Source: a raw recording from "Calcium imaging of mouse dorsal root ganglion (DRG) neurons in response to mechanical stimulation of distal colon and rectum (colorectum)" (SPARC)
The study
The authors remove mouse colorectum with its spinal nerves and dorsal root ganglia (DRG) still attached, stimulate the colorectum mechanically (distension, mucosal shear) and then chemically, and image the ganglia to find which sensory neurons respond and where they lie.

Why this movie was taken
It is one of many recordings made to survey DRGs at several spinal levels. It shows a live T12 ganglion from a male mouse, 22.8 weeks old, zymosan group. VGLUT2 sensory neurons express GCaMP6f (brighter when calcium rises). The stimulus, read from the file name, is fluid flow along the colorectal lining; its onset time is not recorded. Top panel: widefield fluorescence, reduced in size. Bottom panel: the same field, aligned, showing each spot's rise over its baseline relative to its surroundings (black none, white 4%), lightly smoothed in space and time. Whole-field changes are hidden there; focus shifts, movement or drifting debris can also light it up, and rings or crescents are probably dust. 175 frames, 0 to 34.8 s, one in 12 of 2100 kept, so brief events can be missed. Scale not recorded; the record's pixel size and frame rate do not fit this file. Only a small share of the neurons serve the colon, and the recording may be uneventful.

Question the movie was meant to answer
Do any neurons in this ganglion change their calcium signal during mucosal shear of the colorectum, and if so, where and when?

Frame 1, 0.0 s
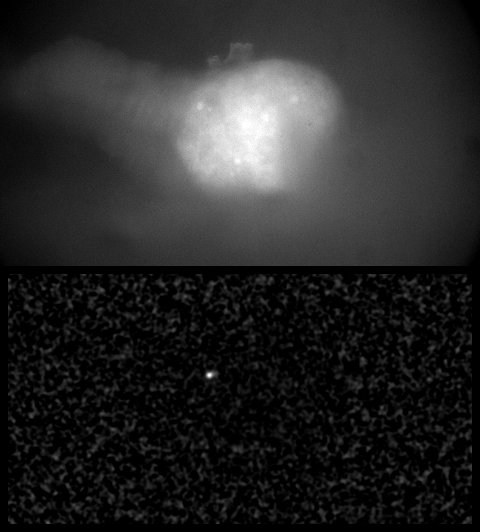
This T12 dorsal root ganglion houses the cell bodies of sensory neurons whose axons run out to the body and centrally to the spinal cord; a small share innervate the colon. When flow shears the mucosa, mechanosensitive endings there can depolarise and fire. Spikes reaching or invading the soma open voltage-gated calcium channels, and GCaMP6f in the VGLUT2 neurons brightens as calcium binds, then dims over roughly a second or more as calcium is cleared. The recording asks which somata, if any, do this during flow. Intracolonic zymosan is used in mice to make the colorectum hypersensitive without marked inflammation (PMC3477568), but one recording cannot show that effect.

The ganglion glows as a rounded mass of crowded, blurred somata, with a dimmer nerve or root trunk leaving one side. A few somata stand out, which may reflect more indicator, higher resting calcium or better focus rather than firing. One compact, roughly soma-sized spot near the trunk-side margin, beside a brighter cell, is already above its own baseline, while the rest of the ganglion shows only noise. This is probably one neuron with raised calcium, perhaps spontaneously active or still recovering from earlier spikes. Because flow onset is unknown, I cannot call it a shear response, and a small local shift remains possible.

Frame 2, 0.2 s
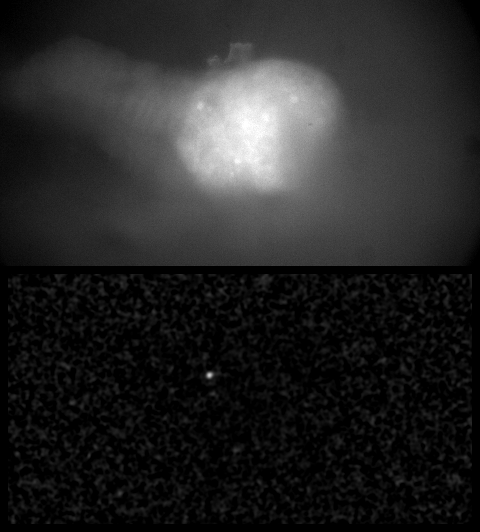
The one active soma near the trunk-side margin stays above its baseline but is slightly dimmer than 0.2 s earlier, and the faint shoulder on its inner side has faded into the noise. Its place has not changed and it is now a compact, round spot, which fits calcium inside a single cell body better than sliding tissue or drifting debris, though a small focus change could still contribute.

A modest drop over this interval is what I would expect if spiking had paused or slowed before the recording began, leaving pumps and exchangers to remove calcium while GCaMP6f slowly releases what it had bound. Two time points cannot establish that decay, and smoothing may alter the first frame. No other soma rises convincingly, so this is not a ganglion-wide response. If the decline continues, this neuron's activity preceded the first frame, and its link to flow would remain unknown.

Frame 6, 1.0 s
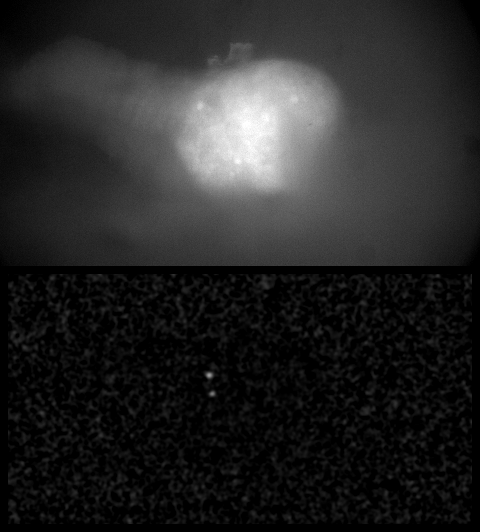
A second neuron is now gaining calcium while the first holds much of its earlier rise. The new soma lies about three soma widths from the first, slightly deeper along the trunk-side flank. Barely above noise at 0.2 s, it rises to a low level by 0.4 s, holds there to 0.8 s, then steps up again by 1.0 s, when it reaches about 70% of its neighbour's signal. In related mouse DRG recordings GCaMP6f takes 1 to 2 s to return to baseline after a spike, so spikes closer than about 2 s summate (PMC6513768). A stepped climb is therefore what a few successive spikes would produce, although temporal smoothing stretches each step.

The first soma dims until about 0.4 s, then levels off, so simple recovery from past activity now looks less likely; low-rate firing could sustain it. Both spots stay fixed and change differently, which argues against one shared tissue shift. Shear could drive both, but unrelated spontaneous firing or coupling through neighbouring satellite glia are alternatives this recording cannot separate.

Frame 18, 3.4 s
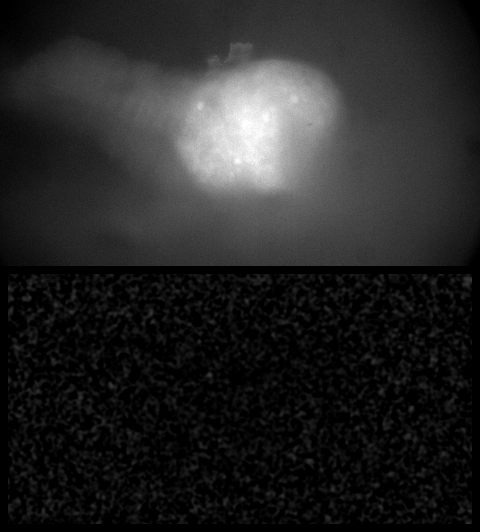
Both neurons lose most of their calcium signal by 3.4 s, but intermittently, as if renewed spiking kept interrupting clearance before it paused or slowed. The first soma brightens slightly to 1.4 s, falls through 2.2 s, rebounds at 2.6 s, then sinks to a faint trace. Its deeper neighbour fades almost to noise by 1.8 s, recovers by 2.2 s, when it outshines the first, and is lost by 3.4 s. Each rebound probably marks a fresh spike or short burst, with calcium entering faster than pumps and exchangers remove it. The final fall over roughly 0.8 s fits clearance plus GCaMP6f unbinding.

The offset rebounds in fixed places weaken the case for a shared focus shift and suggest separately timed firing. The similar endings could reflect a common input that stopped or a coincidence. No other soma joins convincingly, so activity stays confined to this pair, and its link to mucosal shear remains unproven.

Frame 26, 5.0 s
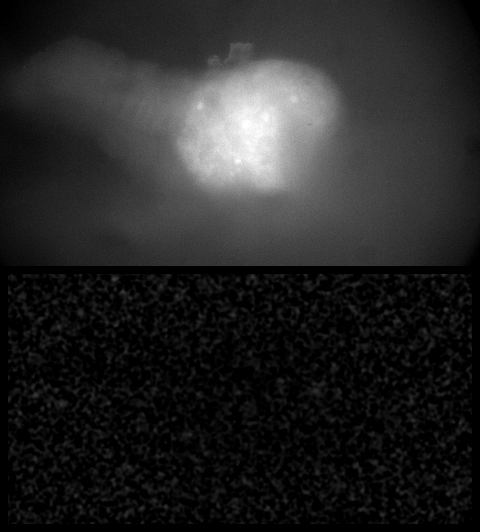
Both active neurons are now at rest as far as this recording can tell. The first soma's faint remnant at 3.4 s sinks into the noise by about 3.6 s, and neither cell rebounds through 5.0 s. The earlier gaps between rebounds were under a second, so this longer silence suggests that their firing has stopped and that pumps and exchangers have returned the cytosol to near baseline. An isolated spike would probably have shown, because in related DRG recordings one usually raises GCaMP6f by over 3% and takes 1 to 2 s to clear (PMC6513768), though haze from crowded neighbours dilutes such a signal here.

Two weak changes begin elsewhere. A broad, diffuse patch appears in the lobe away from the trunk at about 4.0 s and is still there at 5.0 s. It lies beside a small dark speck, but the speck stays in place, so a neuron blurred below the focal plane is a fair alternative to movement. At the ganglion's margin, far along the trunk-side flank from the early pair, a faint compact signal emerges at 4.8 to 5.0 s and may be another soma starting to fire. Both need confirmation. Whether the pair's silence marks the end of flow, adaptation of the endings or a spontaneous pause remains unknown.

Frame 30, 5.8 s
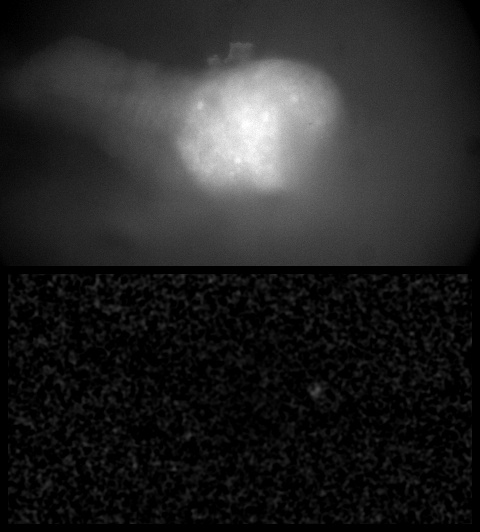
A different neuron now fires at the ganglion's margin. Its compact, soma-sized signal, faint at 5.0 s, climbs through 5.4 s, is strongest at 5.6 s and has begun to fall by 5.8 s without reaching noise. It lies about ten soma widths along the flank from the first active soma, so it is not that cell firing again, and neither of the early pair joins it. So small a rise suggests one spike or a few, with calcium already being cleared. Activity has therefore moved to a third site while the first two rest, as expected if each neuron answers its own input or fires spontaneously rather than all following one shared drive.

The broad patch in the far lobe keeps strengthening through 5.8 s. The dark speck beside it has not shifted with it, and the patch grows smoothly over almost two seconds. A slow calcium rise in a neuron below the focal plane is therefore now more likely than movement, although its blurred outline leaves doubt. Neither change can be tied to flow.

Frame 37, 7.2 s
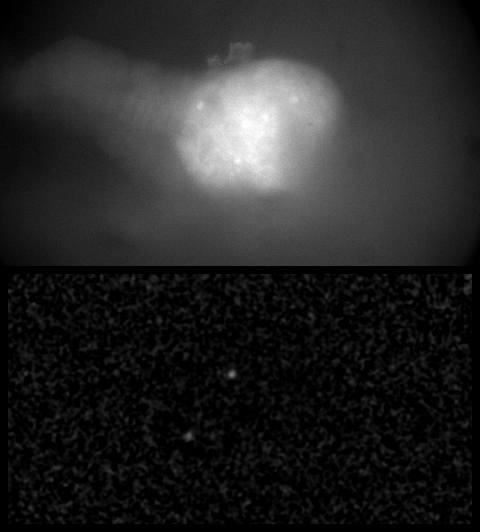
Two neurons now carry raised calcium, and they acquired it differently. The marginal flank neuron, still weakly active at 5.8 s, climbs again from about 6.2 s, peaks at 7.0 s and dips slightly by 7.2 s, as expected if spikes came often enough for calcium to accumulate before clearance caught up. A new soma, deeper in the ganglion, emerges from the noise at 6.8 s and outshines the flank neuron at 7.2 s. That steep onset probably reflects closely spaced spikes. It sits many soma widths from the flank neuron and about four from either of the early pair, so it is a separate cell. The second member of the early pair also fires again, giving a small, brief rise at 6.4 to 6.6 s that is lost by 7.0 s.

Staggered starts at fixed, separate places favour individual firing over a shared tissue shift. A common input such as flow could still recruit endings with different thresholds, but spontaneous firing fits equally well. The broad patch in the far lobe peaks at 6.0 s and is gone by about 6.6 s. It does not follow the ganglion's small jump at 6.4 s, which again favours a blurred neuron over movement.

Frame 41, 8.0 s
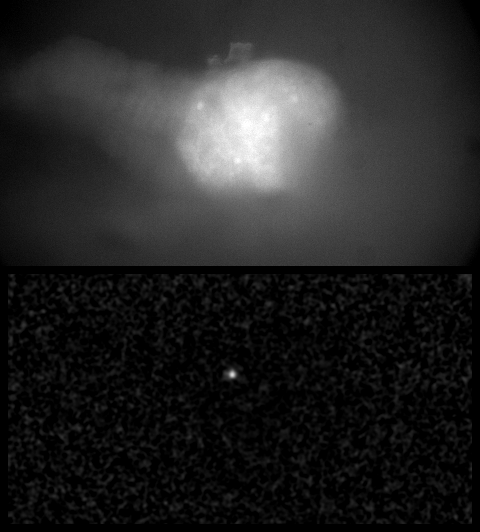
The deeper neuron is still accumulating calcium, while the marginal flank neuron is returning to rest. Signal in the deeper soma climbs at every step from 7.2 to 8.0 s, reaching well above its first level and approaching the top of the 4% scale. A second of unbroken rise means calcium is still entering faster than pumps and exchangers remove it, so the closely spaced spikes that began near 7.0 s have probably become a sustained train. The train need not be fast, because GCaMP6f signals in DRG somata begin to summate once spikes come more often than about one every two seconds (PMC6513768). A faint shoulder develops on its trunk side, perhaps scattered light from the bright soma or a weakly active neighbour.

The flank neuron halves its signal within about 0.4 s and lingers at the edge of the noise from 7.6 to 8.0 s, probably because its spiking stopped or slowed and calcium was cleared. These opposite courses, with the deeper soma fixed in place, argue against a shared focus shift. They suggest separate drives or different adaptation to one drive, but neither can be tied to mucosal flow.

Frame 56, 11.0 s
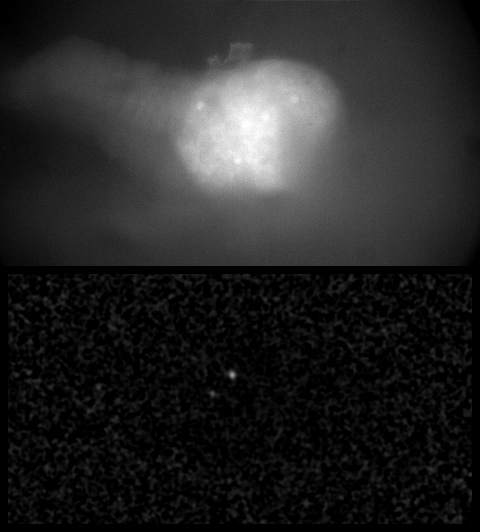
The deeper neuron passes its calcium peak near 8.6 s and settles to a lower level without returning to rest. Its signal falls to roughly half by about 10.0 s, with a small rebound near 9.6 s, then fluctuates around that level to 11.0 s. The earlier pair sank to near noise in about 0.8 s once they fell silent, so this slower, interrupted and incomplete decline suggests that spikes are still arriving at a reduced rate, with entry and clearance roughly balanced on the plateau. Slowly adapting mechanosensitive afferents fire this way under a maintained stimulus, but a fading spontaneous burst, or slow clearance after a large calcium load, could look similar.

The second member of the early pair becomes active again: its soma, a few cell widths away toward the trunk, emerges at 10.8 s and is stronger at 11.0 s, having been in the noise at 10.4 s. It occupies exactly the place where it fired near 1 to 2.5 s and near 6.5 s, so renewed calcium entry from one or a few spikes in the same neuron is likely. The first soma and the flank neuron stay at rest. Flow remains only one possible drive.

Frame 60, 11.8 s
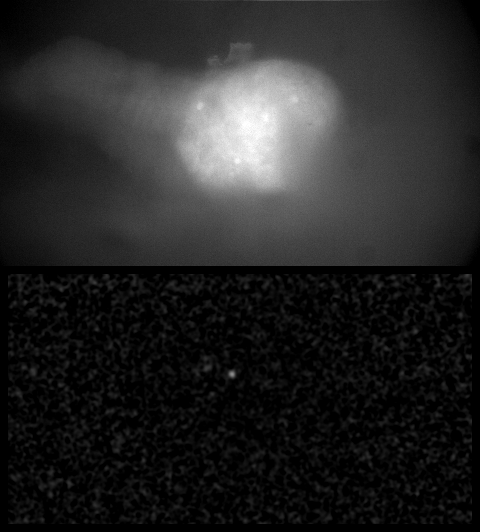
The deeper neuron still holds raised calcium while the early partner completes a brief rise and fall. The deeper soma stays near its 11.0 s level through 11.8 s, extending the plateau from about 10.0 s. Passive clearance alone should have kept lowering it, so continued low-rate spiking now seems more likely than slow recovery.

The partner peaks at 11.2 s, remains clear at 11.4 s and is almost lost by 11.8 s. This rise at an unchanged place marks one or a few spikes whose calcium is then cleared. It has now fired in separate episodes several seconds apart, so it is an intermittent discharger rather than one that stopped after the first seconds.

A weak, uneven patch appears by 11.4 to 11.6 s between the bright cell at the trunk-side margin and the first active soma, and persists at 11.8 s. Its brightest part is compact and about one soma width from the first soma, so it is probably not that cell. The bright cell itself does not change and the ganglion hardly moves, which makes a shift an unlikely cause; a weakly active neighbour, partly out of focus, would fit. These separate time courses suggest individual firing, with no demonstrated link to flow.

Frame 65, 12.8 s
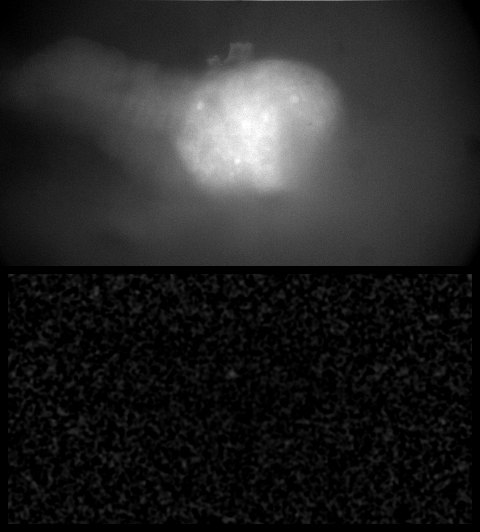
The deeper neuron is finally clearing its calcium, probably because the spikes that held its plateau have stopped or become sparse. Its signal falls step by step from 11.8 s, reaching about 45% of that level by 12.8 s while staying in the same place and still above noise. It halves in roughly 0.8 s, in keeping with the recovery of 1 to 2 s reported for GCaMP6f in mouse DRG somata (PMC6513768). A cell able to clear calcium this quickly would not have stayed level from about 10.0 to 11.8 s without new entry, which strengthens the case for continued spiking during the plateau.

The episode has lasted about six seconds so far: a steep rise, a partial decline, a plateau and then this fall. A stimulus ending, adaptation of the ending or a spontaneous burst running out could each produce it, and without flow timing I cannot choose.

The uneven patch near the marginal bright cell fades from 12.0 s and is gone by 12.2 s, so whatever produced it was brief. No other soma rises convincingly, so activity is confined to this fading signal.

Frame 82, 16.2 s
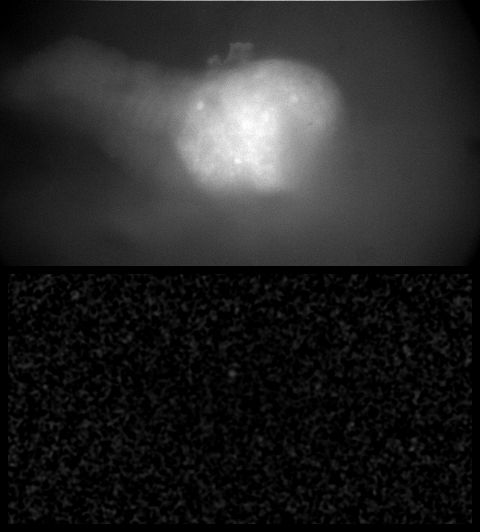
The deeper neuron has not fallen silent but has switched from sustained firing to brief, repeated episodes. Its remaining calcium signal touches the noise at 13.4 s, rises again to 14.0 s and falls to 14.4 s. A second rise is under way at 15.0 s, peaks at 15.4 s and is fading by 16.2 s. Between the two episodes calcium does not return to baseline, so each new burst begins before pumps and exchangers have finished. Each episode stays well below the cell's 8.6 s peak, which suggests a few spikes at a time.

The 14.0 s signal has a shoulder toward the trunk that the rounder later spot lacks, so a neighbour may have contributed then. The weak, uneven patch beside the marginal bright cell returns at about 13.0 to 13.4 s, in the place it held near 11.8 s, and fades by 14.0 s. Its return to one spot without detectable tissue movement makes a weakly active, partly blurred neuron more plausible, though it barely exceeds noise.

Intermittent discharge could come from an adapted ending under weak continuing shear, afterdischarge, or membrane instability at the soma, known in other DRG neurons.

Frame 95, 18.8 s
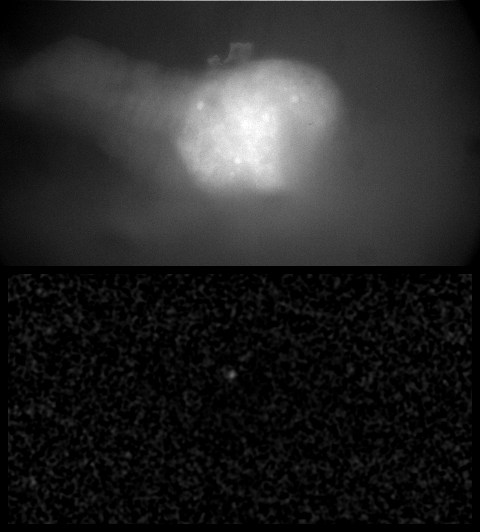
The deeper neuron keeps discharging in separate episodes, completing one and starting another in this interval. Its calcium signal, fading at 16.2 s, climbs from 16.4 s to a peak at 17.2 s, falls to about a third of that by 18.2 to 18.4 s, then rises again in the same place to 18.8 s. The roughly one-second climb probably needs several spikes. Calcium does not quite reach rest before the next episode, so each return means new entry on top of incomplete clearance. Successive peaks at 14.0, 15.4 and 17.2 s come 1.4 and 1.8 s apart, too few to establish a rhythm. Bursting set by the membrane itself or a fluctuating input, perhaps uneven flow, could space them this way.

Toward the trunk, the weak spot beside the marginal bright cell returns at 16.8 s and again at 17.6 to 17.8 s, and is gone by 18.4 s. Its place matches the patch seen near 11.8 and 13.2 s, not the early partner, which stays quiet. The ganglion shifts only slightly here, too little to explain a change of this size, so a weakly active soma is plausible, though it barely exceeds noise. Activity remains local and unlinked to shear.

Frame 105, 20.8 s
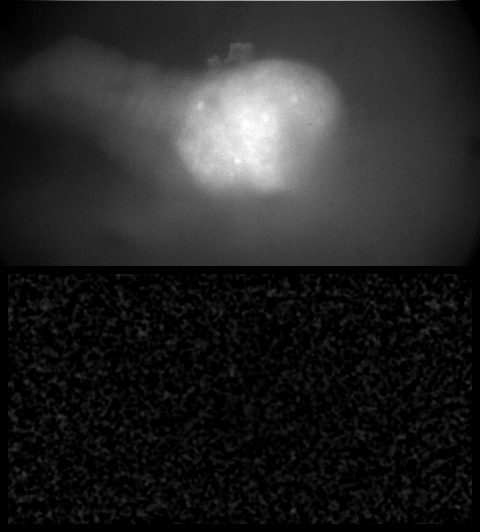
The deeper neuron completes another discharge and then clears its calcium almost to rest. The signal that returned at 18.8 s strengthens slightly to about 19.2 to 19.4 s, so spikes probably continued for at least half a second rather than calcium entering all at once. It is clearly lower by 19.8 s, faint from 20.2 to 20.4 s, and only a weak remnant, hardly above noise, at 20.8 s. This fall of roughly a second resembles the earlier recoveries, as expected if pumps and exchangers clear the calcium once spiking stops or becomes sparse.

This peak comes about two seconds or more after the previous elevation, slightly longer than the spacing I gave at 18.8 s, which weakens the case for a regular rhythm. An adapting ending, uneven flow or intrinsic membrane instability could each produce irregular bursts. No other soma rises convincingly, so activity remains confined to this cell and still has no demonstrated link to shear.

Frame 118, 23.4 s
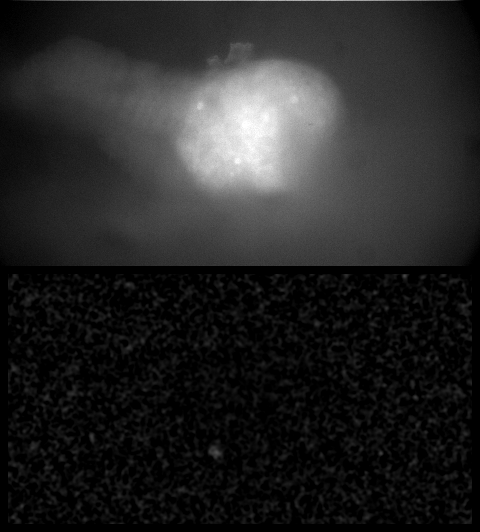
A neuron near the ganglion's free edge, away from where the trunk joins, probably begins to fire as the deeper neuron quiets. Its signal is absent at 23.0 s and stands clearly above noise at 23.4 s, well away from both the deeper and trunk-side marginal cells, so it is a different site. It is nearly twice as wide as the other active somata, as expected of a cell below the focal plane. A rise within 0.4 s fits calcium entry from one or a few spikes. The ganglion does not move measurably at this moment, so an edge shift is unlikely, but a single appearance needs confirmation.

The deeper neuron stays near rest from 21.2 to 22.0 s, gives a weak, small signal that peaks at 22.6 s and has almost gone by 23.0 s, suggesting at most one or a few spikes. About three seconds have passed since its last peak, and its intervals have lengthened from 1.4 to 1.8, 2.2 and now 3.2 s. Its discharge is therefore becoming sparser, and now weaker, as expected from adaptation, fading drive or a burst running down. A late recruit during continuing flow and a chance spontaneous discharge both remain possible.

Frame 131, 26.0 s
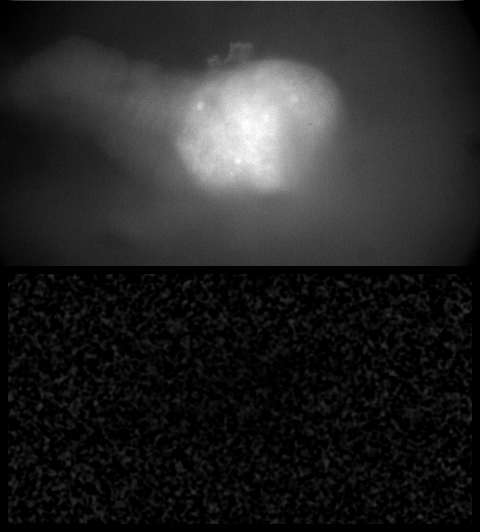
After the edge signal fades, the ganglion enters its longest stretch without clear activity so far. The possible neuron at the free edge stays bright to 23.6 s, drops by half at 23.8 s and is lost by 24.0 s, without returning through 26.0 s. My suggestion that it was beginning to fire repeatedly was therefore too strong. A single spike or a very short burst could produce so small a rise, and the tissue shows no movement that would explain it, but one brief event cannot confirm a neuron.

The deeper neuron gives only a bare trace at 24.0 s and is otherwise silent, more than three seconds after its weak signal at 22.6 s. The early partner shows an equally marginal trace at 23.6 s. Either could be noise. The deeper cell's larger episodes came about two seconds apart, so its spiking has probably stopped or become too sparse to raise calcium clearly. Flow ending, adaptation of its ending or a spontaneous burst running out would all look like this. It has paused and resumed before, so the silence may not last.

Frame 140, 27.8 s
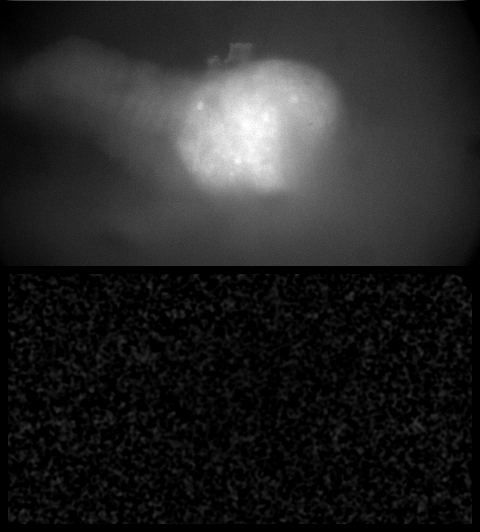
The ganglion stays at rest: no soma rises above noise from 26.0 to 27.8 s, including the deeper neuron, the trunk-side marginal cell and the possible neuron at the free edge. The deeper neuron has now been quiet for about five seconds since its weak signal at 22.6 s, more than twice the usual spacing of its larger episodes. That makes an ordinary gap between bursts less likely and suggests that whatever drove it has ended, or that its ending has adapted below firing threshold. Isolated spikes should mostly be visible in a well-focused soma, because each usually raises GCaMP6f by over 3% and takes 1 to 2 s to clear in mouse DRG (PMC6513768); deep, hazy or dim cells could still fire unseen.

A faint mottling over the trunk at 27.8 s is no stronger than the background flicker and has no soma-like shape, so I do not read it as activity in the axons. The quiet could follow the end of flow, but a spontaneous burst that has run out would look the same.

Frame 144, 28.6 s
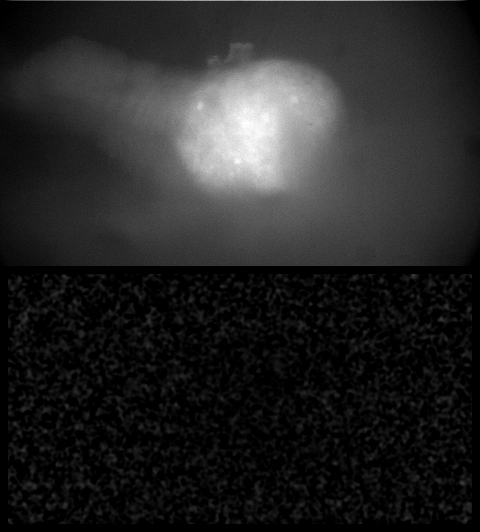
The ganglion remains at rest: from 27.8 to 28.6 s no soma rises above noise, so any firing is confined to cells too deep, dim or hazy to show it. The deeper neuron has now been silent for six seconds since its weak signal at 22.6 s, about as long as its whole first episode of firing lasted. That further favours a drive that has ended or fallen below threshold over an ordinary pause between bursts, although the cell could still resume.

The mottling over the trunk at 27.8 s does not persist or travel toward the ganglion, which supports reading it as noise rather than axonal activity. The bright somata in the direct fluorescence look unchanged, so their brightness continues to reflect indicator content, resting calcium or focus rather than current firing. Without flow timing, this quiet cannot be assigned to the end of shear.

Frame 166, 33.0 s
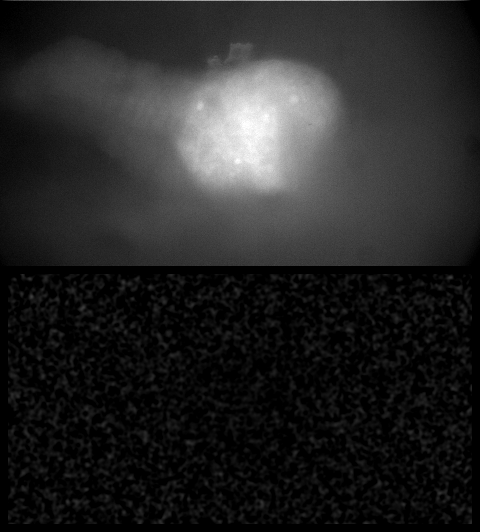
The neuron at the free edge fires once more, in a ganglion that is otherwise at rest. Its broad signal is absent at 30.0 s, rises by 30.2 s, peaks at 30.4 s and is lost in noise by about 30.8 to 31.0 s. It has the same place, width and brief course as the event at 23.4 s, seven seconds earlier, and the tissue does not move enough to imitate it. My doubt about that event was therefore too strong: this is probably a real neuron below the focal plane that gives an isolated spike or a very short burst every several seconds.

No other soma rises above noise from 28.6 to 33.0 s, and the trunk shows no signal travelling toward the ganglion. Fractional flicker is slightly lower over the bright ganglion than around it, so rises like the earlier ones should have been visible.

The deeper neuron has now been silent for over ten seconds since its weak signal at 22.6 s, longer than any pause between its episodes. Its declining discharge has therefore probably ended rather than paused. The other cells fell quiet at different times, so one stimulus switching off cannot simply explain all the endings. Different adaptation to flow or independent spontaneous bursts could, and without flow timing neither can be chosen.

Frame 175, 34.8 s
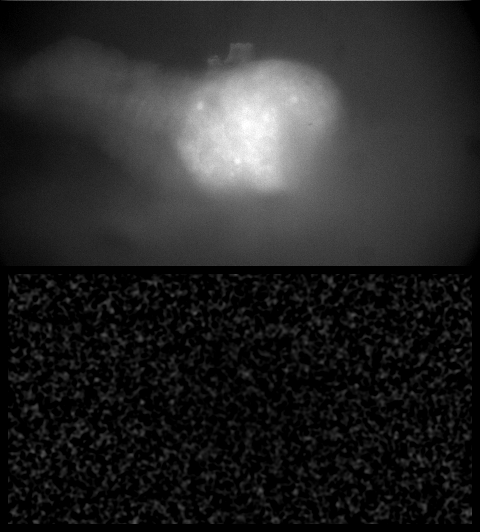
Two neurons discharge just before the recording ends. The early partner, last clearly active near 11 s, brightens from 33.2 s, peaks near 34.0 s and fades to a weak remnant by 34.6 to 34.8 s. It lies exactly where it fired in the first seconds, so a silence of more than twenty seconds was a long pause rather than an end to its firing. The first marginal soma beside the bright cell does not join.

A second, slightly broader soma appears at 33.8 to 34.0 s, peaks near 34.4 s and is still raised at 34.8 s, when noise is higher. It sits about two soma widths deeper into the ganglion than the deeper neuron, which stays silent, so it is a cell not seen firing earlier in this movie.

Rises this short and modest probably reflect one or a few spikes each. The stagger of about 0.4 s in fixed places argues against a shared tissue shift, but fits either a common drive with different delays or chance spontaneous firing. The movie thus shows a few neurons with intermittent calcium signals; without flow timing, none can be called a shear response.

